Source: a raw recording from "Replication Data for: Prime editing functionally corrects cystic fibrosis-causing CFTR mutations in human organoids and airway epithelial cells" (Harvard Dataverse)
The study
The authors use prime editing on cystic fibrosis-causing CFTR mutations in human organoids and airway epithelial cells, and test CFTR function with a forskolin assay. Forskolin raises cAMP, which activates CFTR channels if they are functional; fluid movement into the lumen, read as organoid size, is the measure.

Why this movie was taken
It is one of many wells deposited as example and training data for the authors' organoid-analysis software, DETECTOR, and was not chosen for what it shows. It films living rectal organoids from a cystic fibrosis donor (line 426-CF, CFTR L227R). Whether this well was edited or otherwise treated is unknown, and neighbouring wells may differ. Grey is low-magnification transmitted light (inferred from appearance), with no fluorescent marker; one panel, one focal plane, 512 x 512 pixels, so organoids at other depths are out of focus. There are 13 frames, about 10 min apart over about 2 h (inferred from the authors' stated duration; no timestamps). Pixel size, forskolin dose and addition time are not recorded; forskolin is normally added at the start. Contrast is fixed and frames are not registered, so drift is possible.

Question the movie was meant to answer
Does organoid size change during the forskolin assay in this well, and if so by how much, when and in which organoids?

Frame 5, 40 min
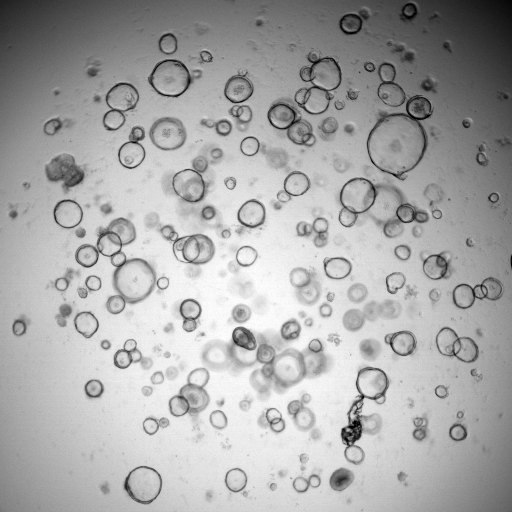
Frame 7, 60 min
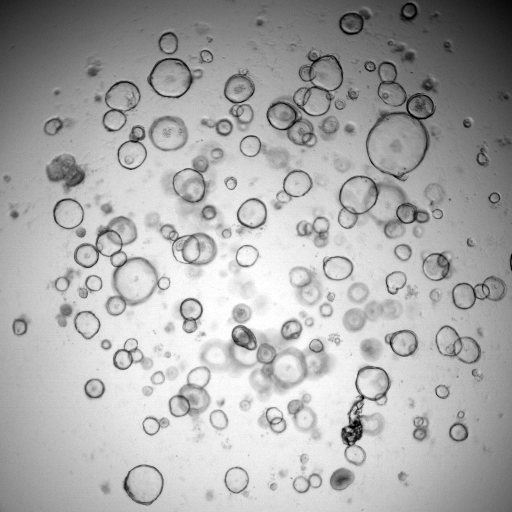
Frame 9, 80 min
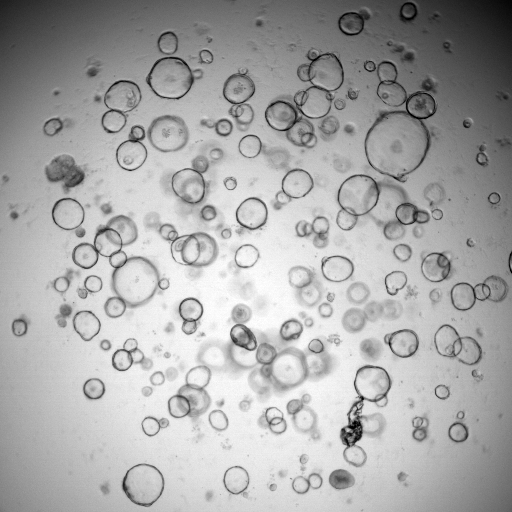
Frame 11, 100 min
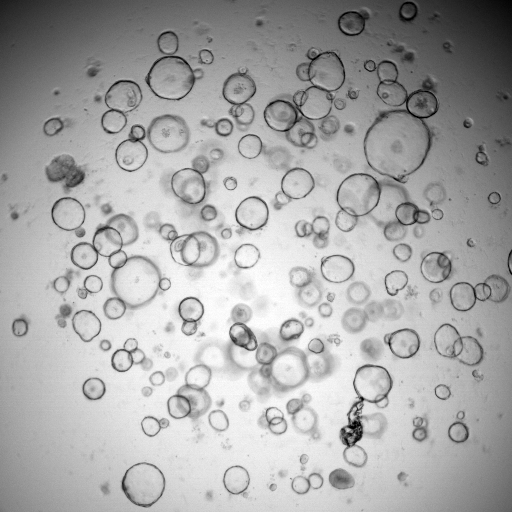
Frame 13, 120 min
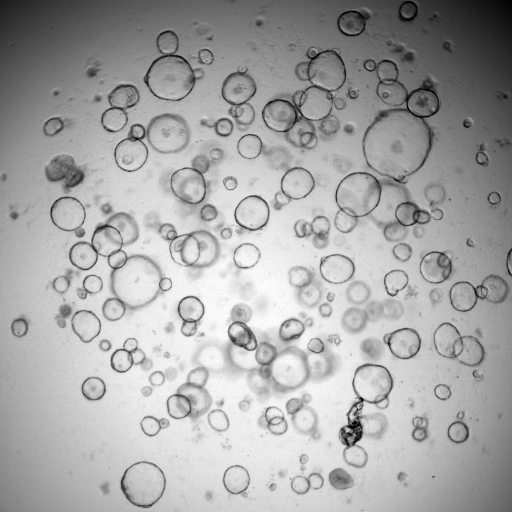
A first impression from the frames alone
Single organoids lose fluid within one frame interval while neighbours keep swelling, and one refills to about its previous width. Seen: two small cysts narrow by about a sixth between 60 and 70 min. A wedged one loses about a quarter of its width by 110 min, and two larger ones lose about a fifth between 110 and 120 min, with thicker or crumpled walls. The one beside the large left cyst widens again to about its former width by 120 min. Known: fill, rupture and refill cycles occur in other organoids, mostly small ones (PMC7903752). Inference: a local break or junction opening under pressure that reseals while secretion continues. Active contraction or brief paracellular leak is also possible. Leaks hide secretion, so a well-average size would understate transport.

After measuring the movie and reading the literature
Swelling organoids suddenly shrink, and one refills
In three wells of gut organoids swelling over two hours, 13 organoids (5, 4 and 4 per well) abruptly shrank between two pictures while most neighbours kept growing, and one of the seven filmed long enough to see any recovery grew back to its former width.

What cannot be tested comes first: this dataset has no dye, junction marker, z-stack, faster sampling or non-swelling well, so how the fluid leaves, or whether contraction expels it, is untested.

What is seen is solid. Forskolin normally inflates an organoid by driving fluid into its lumen, and 61 well-tracked organoids here reach a median 1.72 times their starting diameter. All five organoids named by the first reader instead shrink within one interval: 17% and 26% at 60-70 min, 39% at 100-110 min, 23% and 25% at 110-120 min (pictures). As spheres, that is about 43-78% of the volume. The small cyst beside the large left one regrew fully, from 8.8 to 10.9 px; the upper one partly. The other three had one later frame or none.

The two sister wells each show four events, 13 in all against 61, 63 and 68 intact well-tracked organoids, but three of these eight are drops of only 11-13%, near the worst step of an organoid counted as intact. Only 1 of the 7 organoids with any later frame refilled fully.

Could imaging make this? Field-wide drift and focus do not explain it. With one focal plane, tilt or movement could explain some small or overlapping cysts, though hardly the two large ones, whose sharp outlines shrink all round. Ten-minute sampling may make a gradual loss look sudden.

Escape through a local opening under pressure is the most plausible cause (inference). Supporting it, all events fall after frame 7, and 12 of 13 end above their starting size. Against it, only 6 of 13 were more swollen than their intact neighbours, walls did not thicken in 4 of 13, some organoids stalled or declined before the drop, two drops coincide with a small image shift, and the late timing is post hoc with noisier early tracking. Rupture and junction leak cannot be separated. The effect on the well total is small, 2.59-fold instead of 2.65-fold, so leaks hide secretion in single organoids but barely in the average.

The source paper could not be read. The nearest paper opened, PMC7903752, describes inflate-collapse-refill in pancreas and bile-duct cancer organoids; burst and repair is described in kidney cysts, and intestinal inflation-collapse is the title of a 2021 paper I could not open. What remains is a new setting for a known behaviour, in three wells of one donor line, with one complete refill.

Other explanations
1. Brief junction leak without a wall break: not separable from rupture; included in the 65%. Gradual decline before some drops favours it.
2. Active contraction: about 10%. Fits thicker walls; untested, and fluid would still need an exit.
3. Change of plane, tilt or shape at constant volume: about 10% for the set, more for the upper-cluster cyst, s11 #74 (blurred wall, width 4.0 to 5.75 px) and the smallest cysts. Against for the two large cysts: wall sharp and outline smaller in every in-plane direction.
4. Tracking noise: excluded by eye for the five named; possible for the 11-13% replicate events.
5. Cell death: not excluded for the organoids that drop in the last interval (2 of 5 here, 6 of 13 overall).
6. Stage or plate disturbance: two of five drops coincide with the 0.7 px shift at f6-7 to f7-8; the others do not. Not excluded as a trigger.
7. Emptying into, or squeezing by, a touching neighbour: several touch or overlap others; neighbour gain and contact enrichment were not quantified.
8. Reabsorption of fluid: unlikely in one interval, not tested.

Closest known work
PMC7903752 (opened, passages), nearest opened: mouse pancreas and human cholangiocarcinoma organoids inflate, suddenly collapse to about initial size and re-expand, mostly small ones; modelled as pressure rupture. Same: abrupt drop and refill. Differs: tissue, days-long culture at 30-min intervals, no forskolin. What is left as new: the same kind of event in forskolin-assay CF rectal organoids within 2 h, ending above initial size in 12 of 13.
PMC10997591 (opened, passages): over-inflated MDCK cysts appear to burst, can repair, and mostly stop inflating; it states that intestinal organoids show CFTR-mediated inflation and collapse. Differs: electrical drive, kidney cysts.
Tallapragada 2021, 'Inflation-collapse dynamics drive patterning and morphogenesis in intestinal organoids' (PMC8419000; NOT opened, seen in reference lists): by title the closest tissue match, and may leave little new.
PMC10572896, PMC10931982, PMC13763470, PMC9171199 (word-searched for burst/collapse/rupture): no match. PMC8356249: swelling passages only. PMC9858500: no match. PMC11999871: only the Tallapragada reference.

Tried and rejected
Whole-field drift or defocus: rejected as sole cause. Single-plane imaging and projection: could produce or exaggerate narrowing of individual overlapping or small organoids, and volumes rest on a sphere assumption; no averaging is involved, and 10-min sampling could make a gradual loss look sudden. Leaks distort the well average: came out small. Tracked area at f13 is 2.588x against 2.647x without drops in this well, 2.634 vs 2.649 in s10, 2.692 vs 2.70 in s11. Common strain threshold: not found. Early collapses: those flags inspected were tracking errors, but not all flags were inspected. First full tracking run gave no output. Event share is approximate: events were picked by automatic flag plus eye, some below the quality filter applied to intact tracks, and out-of-focus or overlapping organoids are missed. No tool calls remained to run further tests.

